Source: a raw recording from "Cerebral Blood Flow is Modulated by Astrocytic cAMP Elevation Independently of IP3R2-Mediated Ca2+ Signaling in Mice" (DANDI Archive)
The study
The authors ask whether a rise in cAMP in astrocytes, which wrap the brain's blood vessels, changes vessel diameter, and whether this needs calcium release through the IP3 receptor type 2. bPAC, a bacterial enzyme that makes cAMP under blue light, was expressed in mouse cortical astrocytes by AAV; other recordings use knockouts, startle or whisker stimulation.

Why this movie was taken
It is one of many recordings, from a control mouse in the comparison group for the bPAC mice (female C57BL/6j, 11 weeks, awake). Exactly what the controls express besides the sensor is not stated. Somatosensory cortex is seen from above with a one-photon macroscope. Left: fluorescence of Pink Flamindo in astrocytes, brighter when cAMP rises; vessels are dark and single cells are not resolved. Right: smoothed brightness change from the first 18 s (mid-grey none, white brighter, black dimmer; -12% to +12%). A 1 s blue-light pulse falls at 18.9 to 19.9 s; its even flash is light leak. Clip 0 to 119.2 s, 150 frames, about 0.8 s apart, each averaging 4 raw frames; an excerpt of a longer recording. Scale not recorded. Motion and bleaching are uncorrected; blood volume, movement and bleaching also alter brightness.

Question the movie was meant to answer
Does brightness over the cortex or vessels change after the blue-light pulse in a control mouse, and if so where and when?

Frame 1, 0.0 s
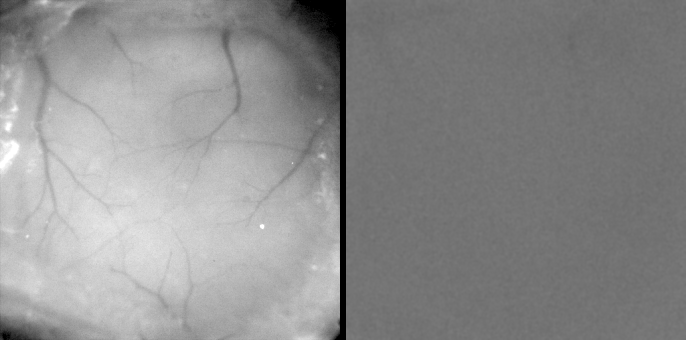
Astrocytes fill the cortex beneath this window and press their endfeet against its vessels, so the tissue glows with Pink Flamindo while the branching pial vessels stand out as dark trees, because blood absorbs light and lacks the sensor. Whether each trunk is an artery or a vein cannot be told from this view. In astrocytes generally, noradrenaline and other signals acting through Gs-coupled receptors drive adenylyl cyclase to make cAMP, phosphodiesterases remove it, and the sensor brightens as it accumulates. Arterial smooth muscle sets vessel diameter, and the study asks whether astrocyte cAMP can influence it. Here blue light will reach a comparison mouse, testing what light, arousal and blood flow do to the signal without the bPAC group's light-driven cAMP synthesis.

At this moment, before the pulse, the astrocyte population sits close to its resting cAMP level: the change map is nearly uniform, at most about a percent below the baseline average, with no patch of active tissue. Only a faint dimmer trace follows the thick upper vessel, which probably reflects a slight difference in its calibre or a small brain movement. The animal is awake, so such spontaneous fluctuations are expected, and a uniform map does not mean that cAMP turnover has stopped.

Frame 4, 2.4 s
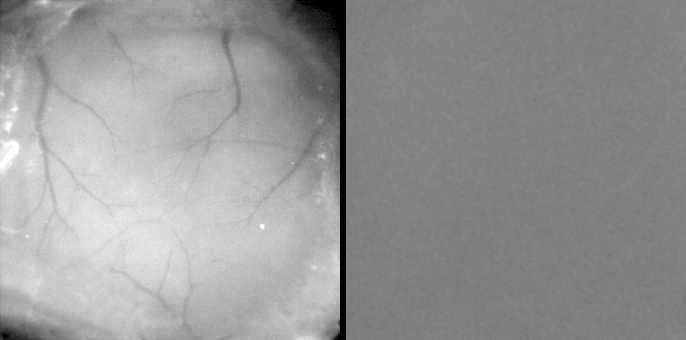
The cortex stays in its resting state, with only a slow, shallow drift in signal: Pink Flamindo brightness climbs by roughly one percent over these 2.4 s, from just under the baseline average to about level with it. The rise is equally strong over tissue and vessels and has no source or spreading front. Locally released noradrenaline or a single active area would be expected to give a patchier pattern, so a common cause is more likely. A small fall in blood volume throughout the cortex, letting more light escape, or a settling of the illumination could each do this; a brain-wide cAMP rise cannot be excluded, but nothing here singles it out.

The pial vessels keep their calibre as far as this view can resolve. The dim trace on the upper trunk has gone, and a faint bright line along the large vessel on the opposite side lasted only one frame, which fits brief brain movement or pulsation better than sustained dilation or constriction.

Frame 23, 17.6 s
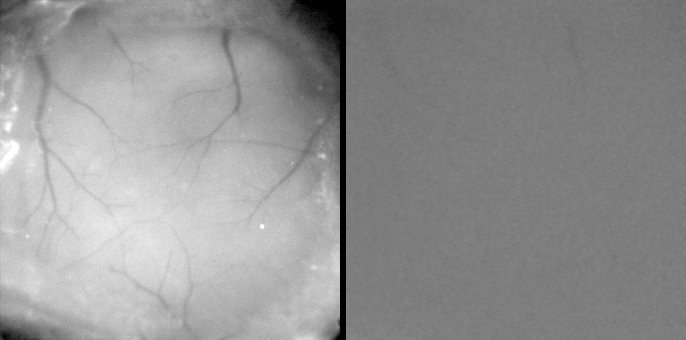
The resting cortex goes through a spontaneous vascular event before any blue light arrives, and the large vessels probably lose blood for a few seconds. From 3.2 to 6.4 s the pial trunks and their branches on both sides of the window become about 0.3-0.7% brighter than adjacent tissue, together with tissue near the upper margins; the lines have almost gone by 7.2 s. The vessels' dark shadows become roughly 10% shallower in the larger trunks while their apparent width holds or shrinks by up to 4%. Blurring strong enough to do this would have widened them, so loss of focus is unlikely to be the main cause. The brain also sits slightly sideways from 4.8 s, by about 3% of the side trunk's width, so a body movement may accompany the event. In other awake mice, locomotion first lowers haemoglobin in large draining veins [PMC11931294]; behaviour is not recorded here. From 8.0 to about 11 s the side trunk is darker than tissue, perhaps as it refills.

The tissue peaks about 0.6% above baseline at 3.2 and 7.2 s, then drifts to 0.2-0.6% below it by 16.8-17.6 s. An endfoot cAMP rise is unlikely, because astrocyte cAMP usually clears more slowly. Any response to the pulse must exceed these fluctuations.

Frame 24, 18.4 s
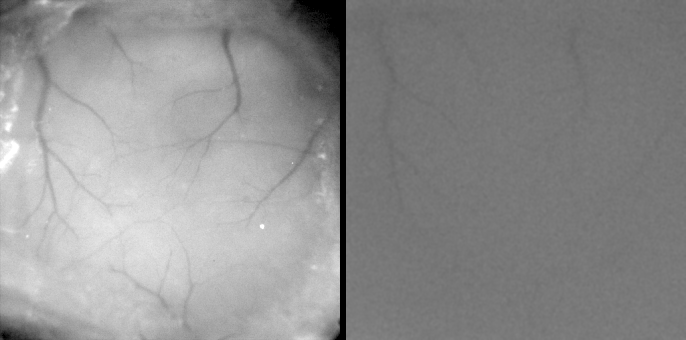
The pial vessels darken together just before the blue light, probably because they hold slightly more blood. Within one 0.8 s step, the large trunk and its daughter branches on one side and the thick upper trunk turn a percent or two dimmer than baseline, while the tissue between them slips roughly half a percent further down. Haemoglobin absorbs both the excitation and the emitted light, so a small dilation would produce this vessel-following pattern with a weaker dimming of the surrounding tissue. Brain movement that brings the vessels into sharper focus could also do so. A fall in endfoot cAMP is less likely, given how abruptly the lines appear.

The light leak of the pulse is absent, so this change does not look light-driven. It is opposite in sign to the 4.8 s event and resembles the faint dimming at 9.6 s, perhaps spontaneous vasomotion or arousal. Vascular dimming that continues after the pulse could therefore have begun before it.

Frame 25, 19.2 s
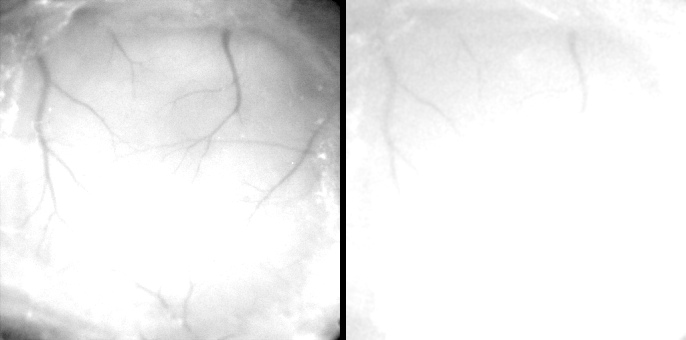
The cortex is now receiving the blue pulse, and the sudden glow is light leak rather than astrocyte signalling. Astrocyte cAMP usually builds over seconds, and took about 33 s to peak when noradrenaline fibres were driven in awake cortex [PMC6981284], whereas here brightness passes the +12% limit across most of the window within one step, even near the non-neural margins. Any Pink Flamindo response is therefore hidden.

The leak is not spatially even: it saturates the lower and central cortex and is weaker toward the upper edge, where it adds roughly 9-11%. There the pial trunks gain proportionally less than the tissue around them. A uniform added glow would do the opposite in dark vessels, so the extra light has probably passed through tissue, perhaps as scattered blue light or blue-excited fluorescence, and been absorbed by haemoglobin. These vessel lines are therefore not evidence of dilation.

The trunks still visible show no obvious calibre change. In naive mice, trains of blue light alone have raised blood flow in the neocortex and dilated arterioles of the olfactory bulb [PMC5290324], and an awake mouse may also be aroused by a flash, so the informative period begins once the leak ends.

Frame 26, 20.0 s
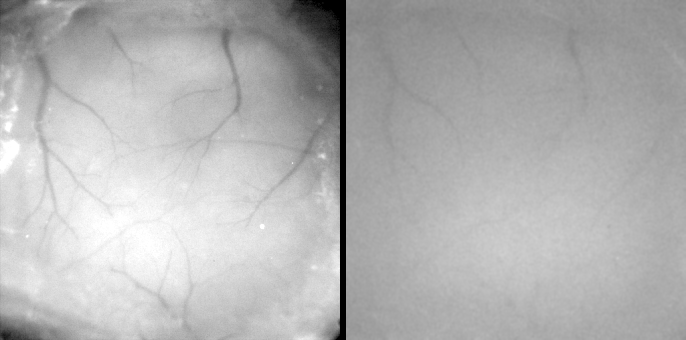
The cortex comes out of the flash with no response that can be assigned to astrocyte cAMP. Most of the added glow vanishes within one 0.8 s step, and the pial branches hidden by saturation reappear in the same layout. Sensor brightness driven by cAMP would not be expected to collapse so fast, because phosphodiesterases generally take seconds or longer to clear it.

Brightness remains above baseline by roughly 5-6% in the lower central cortex and 2-3% toward the margins. This gradient repeats that of the flash, so the residue is probably the tail of the pulse averaged into this frame, or a brief after-effect of blue light on the sensor. An early cAMP rise where light was strongest cannot be excluded; persistence or growth would favour it.

The main trunks gain less than the tissue, leaving faint darker lines. Haemoglobin absorption of residual light, plus the extra blood suspected at 18.4 s, could explain them; no calibre change is resolvable, so light-evoked dilation is not shown.

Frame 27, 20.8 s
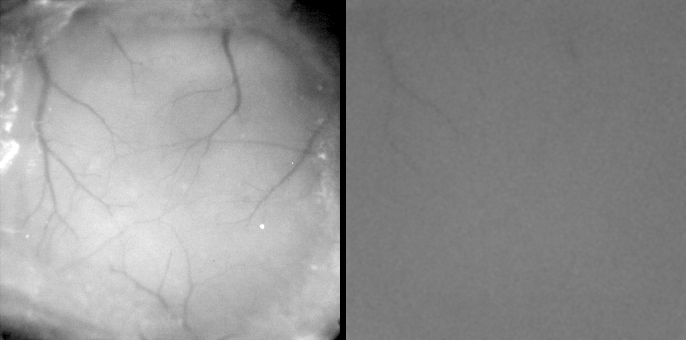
The astrocyte population is back near its pre-pulse signal, so the residue at 20.0 s was not the start of a lasting cAMP rise. Pink Flamindo brightness falls by roughly 6% in the lower central cortex and less toward the margins. What remains is a shallow slope, from about 0.3% below baseline in the lower centre, where the light was strongest, to about 1.4% below at the upper margin. The lower centre is thus less than half a percent brighter than just before the pulse, which could be the last of a blue-light after-effect or an ordinary fluctuation. Loss of most of the gradient within 0.8 s fits the last of the blue light being averaged into the previous frame; clearance by phosphodiesterases would probably have been slower. A slower cAMP response could still develop.

The large side trunk, its daughter branch and, more weakly, the thick upper trunk remain a few tenths of a percent dimmer than the tissue beside them. With most of the added glow gone, absorption of leaked light explains these lines less well. They follow the vessels that darkened at 18.4 s, so slightly greater blood content probably persists from before the pulse. Light-evoked dilation is not shown: the trunks' apparent width is within about 2% of its pre-pulse value.

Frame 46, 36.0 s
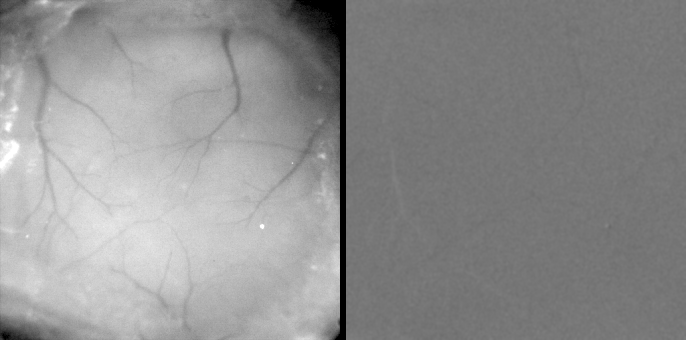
The cortex goes through a transient brightening about 7 s after the pulse, led by its vessels, but the astrocytes show no sustained cAMP response. Pink Flamindo signal first dips to just over 1% below baseline at 22.4 s, partly recovers, and dips again at 25.6 s. At 26.4-27.2 s the whole visible pial network then becomes 0.3-0.6% brighter than tissue, the upper margins glow, and the tissue climbs to about 0.2% above baseline. The tissue falls back by 28.0 s, the vessel lines last to 29.6 s, and by 31.2 s the vessels are darker than tissue.

This repeats the sequence at 3.2-9.6 s, before the light, including a slight sideways brain shift. The larger trunks' shadows again weaken by about 10% without widening, so a brief loss of blood fits better than defocus. The flash may have aroused the mouse, but a spontaneous episode is as likely, and startle in other awake mice raised astrocyte calcium without a cAMP surge [PMC6981284].

From 31 to 36 s the tissue stays about 0.5-1% below baseline, while the side trunk's lower part turns slightly brighter and the upper trunk stays faintly dim. The trunks' apparent width stays within about 2% of its pre-pulse value. A small cAMP change offset by bleaching or blood volume would be missed.

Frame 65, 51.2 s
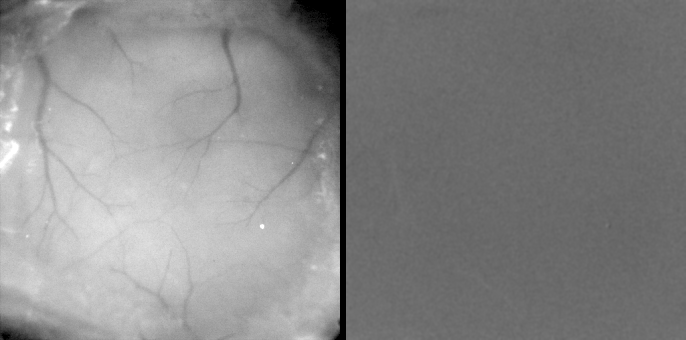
The astrocytes still show no cAMP rise more than 30 s after the pulse, although noradrenaline-driven astrocyte cAMP elsewhere peaked at about 33 s [PMC6981284]. Pink Flamindo instead dims evenly across the cortex, from just under 1% below baseline to about 2% below. The signal changes little until 40.8 s and most of the fall comes afterwards, so smooth bleaching probably does not account for all of it. More blood in unresolved capillaries, lower illumination or a modest fall in cAMP could contribute. The pial trunks are no darker than the tissue at 51.2 s, which argues against dilation confined to the large vessels.

A brief swing interrupts the decline. At 46.4 s the pial vessels on both sides of the window, and faintly the upper trunk, brighten slightly together; one step later, at 47.2 s, the tissue has recovered to about 0.7% below baseline while the vessel lines fade. By 48.0 s the side and upper trunks are darker than tissue, and the tissue is falling again. Large vessels losing blood and then refilling slightly ahead of smaller ones would give this order. It is a weaker repeat of the event before the light at 4.8 s, so a spontaneous vascular fluctuation is more likely than a delayed light response. No lasting calibre change is resolvable.

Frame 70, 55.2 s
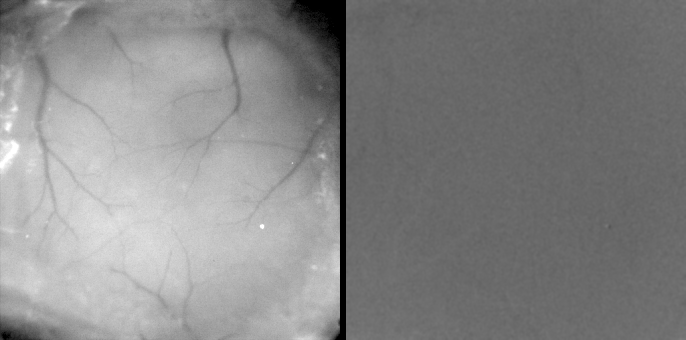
The astrocytes still show no cAMP response; over these 4 s the cortex only fluctuates around its dimmed level. Pink Flamindo signal recovers by almost a percent by 52.8 s, then returns to about 2% below baseline at 55.2 s. Bleaching does not reverse like this, so part of the fall I noted at 51.2 s was probably a transient dip on top of slower dimming. A widespread rise and fall in cAMP within seconds is less likely than a small change in blood volume or illumination.

The pial vessels change sign within about 2 s: the trunks on both sides and the upper trunk are faintly bright at 52.0-52.8 s, then the side trunk and its daughter branches are dimmer than tissue at 54.4 s, the upper trunk more weakly. Little remains at 55.2 s. Brief emptying and refilling could do this, and the brain shows no measurable sideways shift. The dimming resembles the one before the light at 18.4 s, so it need not be light-driven; no lasting calibre change is resolvable.

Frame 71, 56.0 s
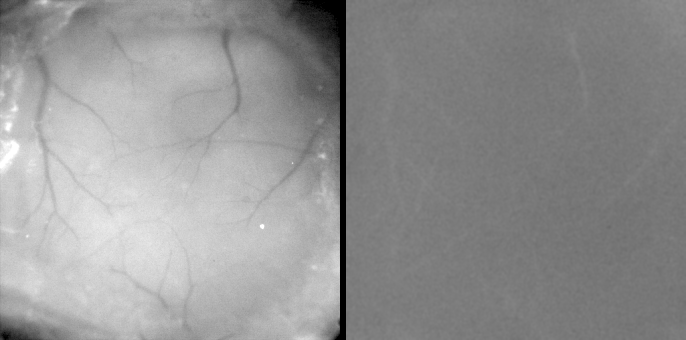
The cortex recovers most of its earlier dimming in a single 0.8 s step. Pink Flamindo signal rises from about 2% to roughly half a percent below baseline, almost evenly and out to the window margins, with no source or spreading front. Astrocytes would probably not raise cAMP this abruptly everywhere, so a brief change in blood volume, brain position or illumination is more likely. The rebound also shows that much of the dimming since 40.8 s was reversible, which weakens bleaching or a sustained fall in cAMP as its main cause.

The upper trunk brightens most clearly above the tissue, with fainter lines along the side trunk, its daughter branches and the vessel opposite. Less blood in these vessels fits best: the upper trunk's shadow is about 12% shallower but no wider, which defocus would not give, and illumination alone would not pick the vessels out. Similar lines appeared at 4.8 s, before the light, so this need not be a delayed light response, and no lasting calibre change is resolvable.

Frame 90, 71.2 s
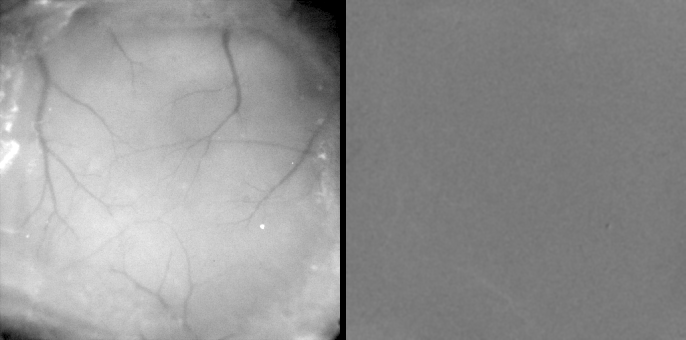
The cortex keeps swinging between brighter and dimmer states, and vessels and tissue now largely swing together. The vessels stay brighter than tissue until about 60 s, are darker at 61.6 s, and brighten again from 64.0 to 66.4 s along the side trunk, its branches, the upper trunk and lower vessels, with the tissue back at about baseline. By 68.8 s the tissue is roughly 1.4% below baseline and the trunks on both sides are darker still, and at 71.2 s nearly all of this has gone. Less and then more blood throughout the cortex would produce this pairing, because haemoglobin absorbs most where vessels are large. The vascular swings since 46 s recur irregularly, every 5-8 s, which lies in the 0.05-0.25 Hz band of vasomotion, known to come in episodes in awake mice [PMC12361817]. Arousal or body movement could drive them too. At 58.4 s the upper side trunk is bright while a lower vessel is faintly dim, so the vessels do not always change together.

The return to baseline at 64.0 s suggests bleaching has cost little signal so far. No sustained astrocyte cAMP rise or lasting calibre change is resolvable 50 s after the light.

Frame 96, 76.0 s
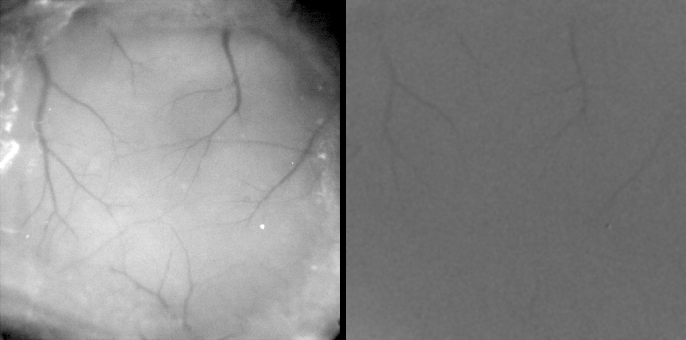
The cortex brightens briefly, then probably takes on blood. Pink Flamindo signal climbs from about half a percent below baseline to half a percent above it at 72.8 s, then falls over the next 3 s to roughly 2% below. The pial vessels, faintly bright at 72.0 s, are already darker than the tissue at 73.6 s: the side trunk and its daughter branches most, the upper trunk and the vessel opposite more weakly. By 76.0 s the upper trunk with its side branches is dimmer still.

Vessel dimming in four successive frames outlasts most earlier episodes, and it appears early while the tissue keeps darkening. That order fits larger vessels filling first and smaller ones following, as in a slow vasomotor or arousal-linked swing; a change of focus could mark the vessels but explains the steady tissue fall less well. An astrocyte cAMP decline cannot be excluded. Similar swings before the light, and the delay of over 50 s, argue against a response to the pulse. No calibre change is resolvable.

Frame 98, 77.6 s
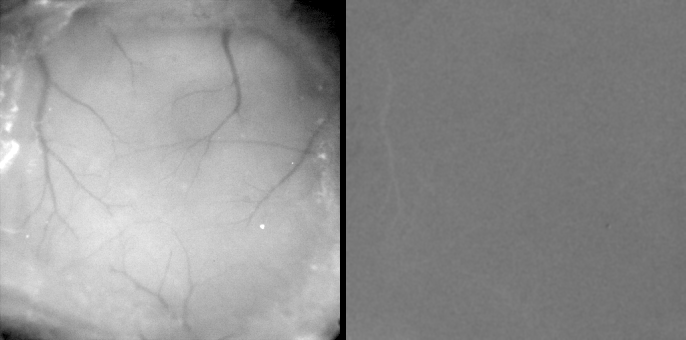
The cortex comes out of the dim swing, and the side trunk reverses before the tissue recovers. By 76.8 s this trunk and its lower branches have switched from darker to faintly brighter than the surrounding tissue, while Pink Flamindo signal in the tissue has barely risen. Most of the tissue recovery, from about 2% to 1% below baseline, follows in the next 0.8 s step.

Blood leaving the large vessel before the smaller ones would give this order, mirroring the filling suggested at 76.0 s. By 77.6 s the vessel opposite and the lower vessels are faintly bright as well, although the upper trunk and the side trunk's upper daughter branch only lose their dimness. The reversal is therefore uneven rather than confined to one side. No sideways brain shift accompanies it, so movement or tilt has no direct support here, though a small one could be missed.

The even tissue rebound again argues against a sustained fall in astrocyte cAMP. No calibre change is resolvable, and nothing ties this swing to the pulse.

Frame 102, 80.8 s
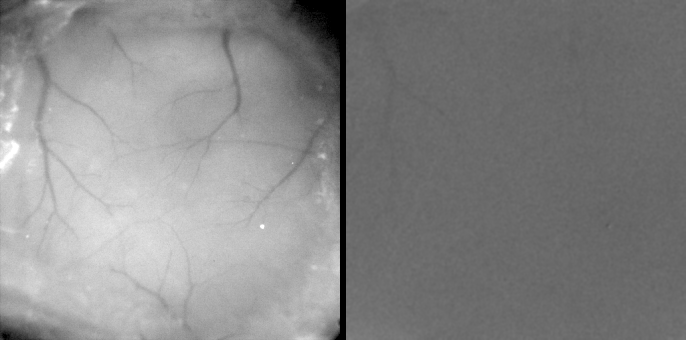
The cortex enters another dim swing, and the large pial vessels again lead the tissue. The side trunk, faintly bright at 77.6 s, loses that brightness within 0.8 s. By 79.2 s it is darker than its surroundings, along with its upper daughter branch, the upper trunk and, more faintly, the vessel opposite. The Pink Flamindo signal in the tissue keeps falling, from about 1% to slightly over 2% below baseline at 80.8 s, as the vessel lines fade, partly because the tissue darkens towards them.

This repeats the order seen from 73.6 to 76.0 s, which gives some support back to filling of large vessels before smaller ones. Spontaneous vasomotion or arousal could drive it, but a focus change could still create the vessel lines, and illumination or a modest cAMP fall could add to the tissue dimming. The swing resembles earlier ones and comes a minute after the pulse, so nothing marks it as a light response; no calibre change is resolvable.

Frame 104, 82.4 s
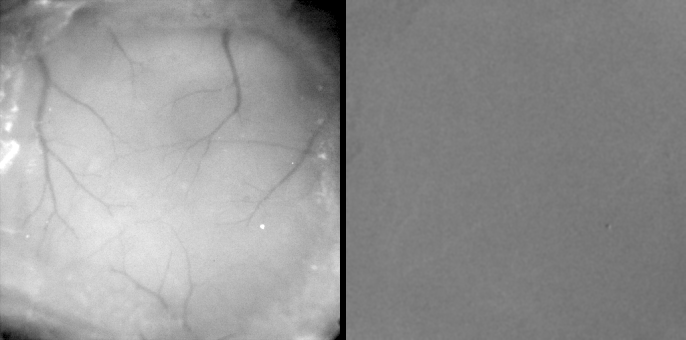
The cortex leaves this dim swing as it left the last one, recovering nearly 2% in under 2 s. Pink Flamindo signal in the tissue rises from slightly over 2% to roughly half a percent below baseline in two similar steps, evenly and with no source or front. The side trunk turns from darker than its surroundings to faintly brighter within the first step, as do the vessel opposite and the lower vessels. A faint trace of this contrast remains at 82.4 s as the tissue catches up.

Blood leaving the large vessels slightly ahead of the smaller ones would produce this order, and the involvement of both sides, as at 77.6 s, fits a shared vascular swing. The vessel lines are close to the noise, however, so a small focus change remains possible. Two dips about 5 s apart, each largely reversed, argue against a sustained cAMP fall or bleaching as their cause. No calibre change is resolvable, and nothing links the swing to the pulse.

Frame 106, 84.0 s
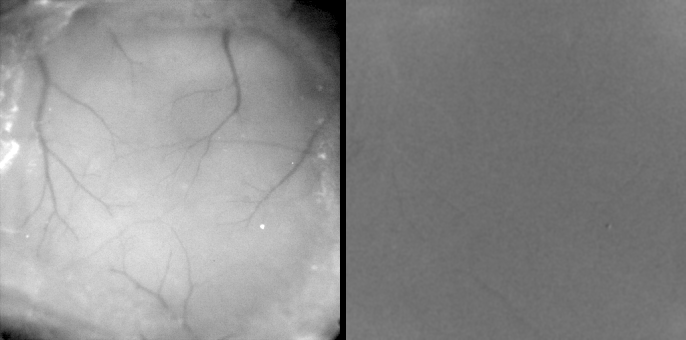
The cortex drops into a third dim swing, but this time the pattern points more to brain movement or tilt than to shared filling of its vessels. Pink Flamindo signal barely changes at 83.2 s, apart from slight brightening near the upper margins and a faint bright line along the side trunk. By 84.0 s most of the tissue has fallen from about half a percent to nearly 2% below baseline, while the upper margins fall less.

The vessels now differ along their length: the side trunk's lower part, its lower branches and a lower vessel are faintly darker than the tissue, whereas its upper daughter branch is, if anything, faintly bright. A similar split appeared at 58.4 s. More blood could still cause the broad dimming, but the large vessels do not clearly lead it, so the filling order I favoured at 80.8 s is not consistent.

A drop this abrupt is unlikely to be astrocyte cAMP clearance. No calibre change is resolvable, and nothing ties it to the pulse.

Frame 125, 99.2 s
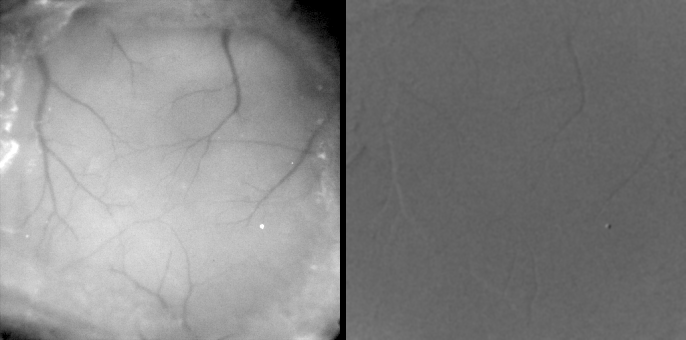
The brain shifts slightly sideways beneath the window while the pial vessels pass through another strong swing, and the cortex then slides into its deepest dimming so far. From 84.8 to 86.4 s the whole pial network is brighter than tissue, with a glow at the upper margins, while the central tissue climbs from about 2% below baseline to half a percent below at 87.2 s. By 88.8 s the trunks are darker than tissue, most strongly the side trunk. Their shadows weaken during the bright phase without widening, so emptying then filling fits better than a focus change.

The displacement starts with this swing, peaks at 85.6 s at about 5% of the side trunk's width, and settles at about 3-4%. A body movement may therefore have moved the brain and disturbed its blood volume together. From 91.2 s the side trunk's lower part, and to some extent the upper trunk, carries the paired dark and bright edges of this displacement. The opposite signs at 99.2 s, side trunk brighter and upper trunk dimmer, therefore need not mean opposite changes in diameter.

Pink Flamindo signal then falls evenly from just over 1% at 92.0 s to nearly 3% below baseline, mostly after 94.4 s, when the displacement was already present. Small-vessel blood volume, illumination or bleaching could contribute; a modest astrocyte cAMP fall cannot be excluded. No cAMP rise or lasting calibre change is resolvable.

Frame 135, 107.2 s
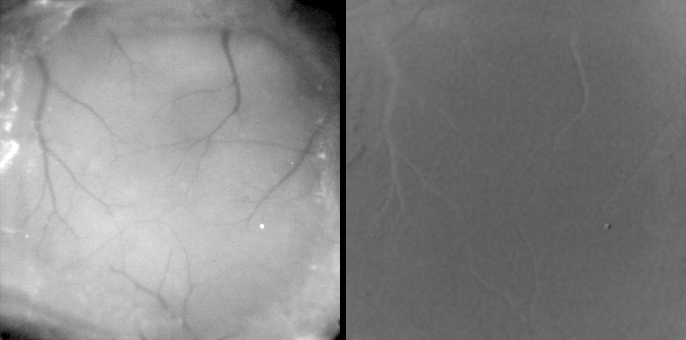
The pial vessels brighten together at 107.2 s while the cortex between them stays dim, probably because the larger vessels lose blood first, with a further small movement of the brain. Within 0.8 s the whole side trunk, its branches, the upper trunk and a lower vessel become brighter than the tissue. The upper margins also lighten, with a diffuse glow around the side trunk's upper end. The trunks' shadows become shallower but not wider, as lower blood content would produce; defocus strong enough to do this should have broadened them. The brain moves slightly further sideways in the same step, so body movement or arousal could underlie both, and a change in tilt may add to the marginal glow. The pattern resembles the event before the light at 4.8 s, so it need not be light-driven.

Until then, the side trunk's weak lines keep changing sign and edge while the earlier displacement persists. Pink Flamindo signal in the central tissue stays near 3% below baseline for about 8 s, longer than the earlier reversible dips. Bleaching, sustained small-vessel filling, illumination or a modest astrocyte cAMP fall remain possible. There is no cAMP rise, and no lasting calibre change is resolvable.

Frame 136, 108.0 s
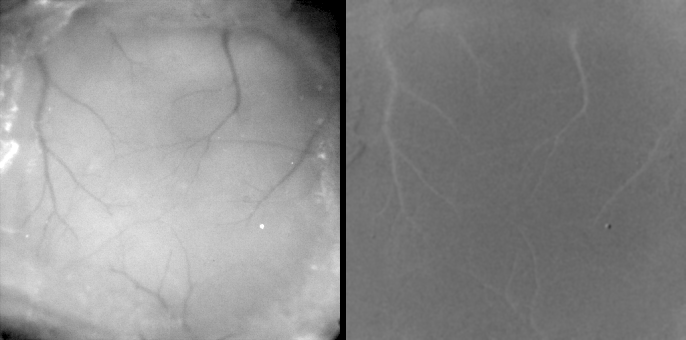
The brightening now takes in the whole visible pial network and reaches the tissue, as a cortex-wide fall in blood volume would. The vessel opposite the side trunk, only weakly marked before, is now clearly brighter than its surroundings, as are a small upper vessel and the side trunk's daughter branches. Pink Flamindo signal in the tissue rises by almost a percent, to about 2% below baseline. Large vessels brightening before the tissue matches the order at 46.4 and 76.8 s and would fit brief constriction or emptying, perhaps linked to arousal. In other mouse cortex, cAMP-blind GFP also changed by about 1% at locomotion onset through blood absorption [PMC12119086].

Brain movement accompanies the event: the upper marginal glow persists and the brain stays displaced sideways. Movement alone fits less well, because the vessels' shadows fade without broadening. The even tissue rise, with no source, does not single out astrocyte cAMP. The pattern again resembles 4.8 s, before the light, and no lasting calibre change is resolvable.

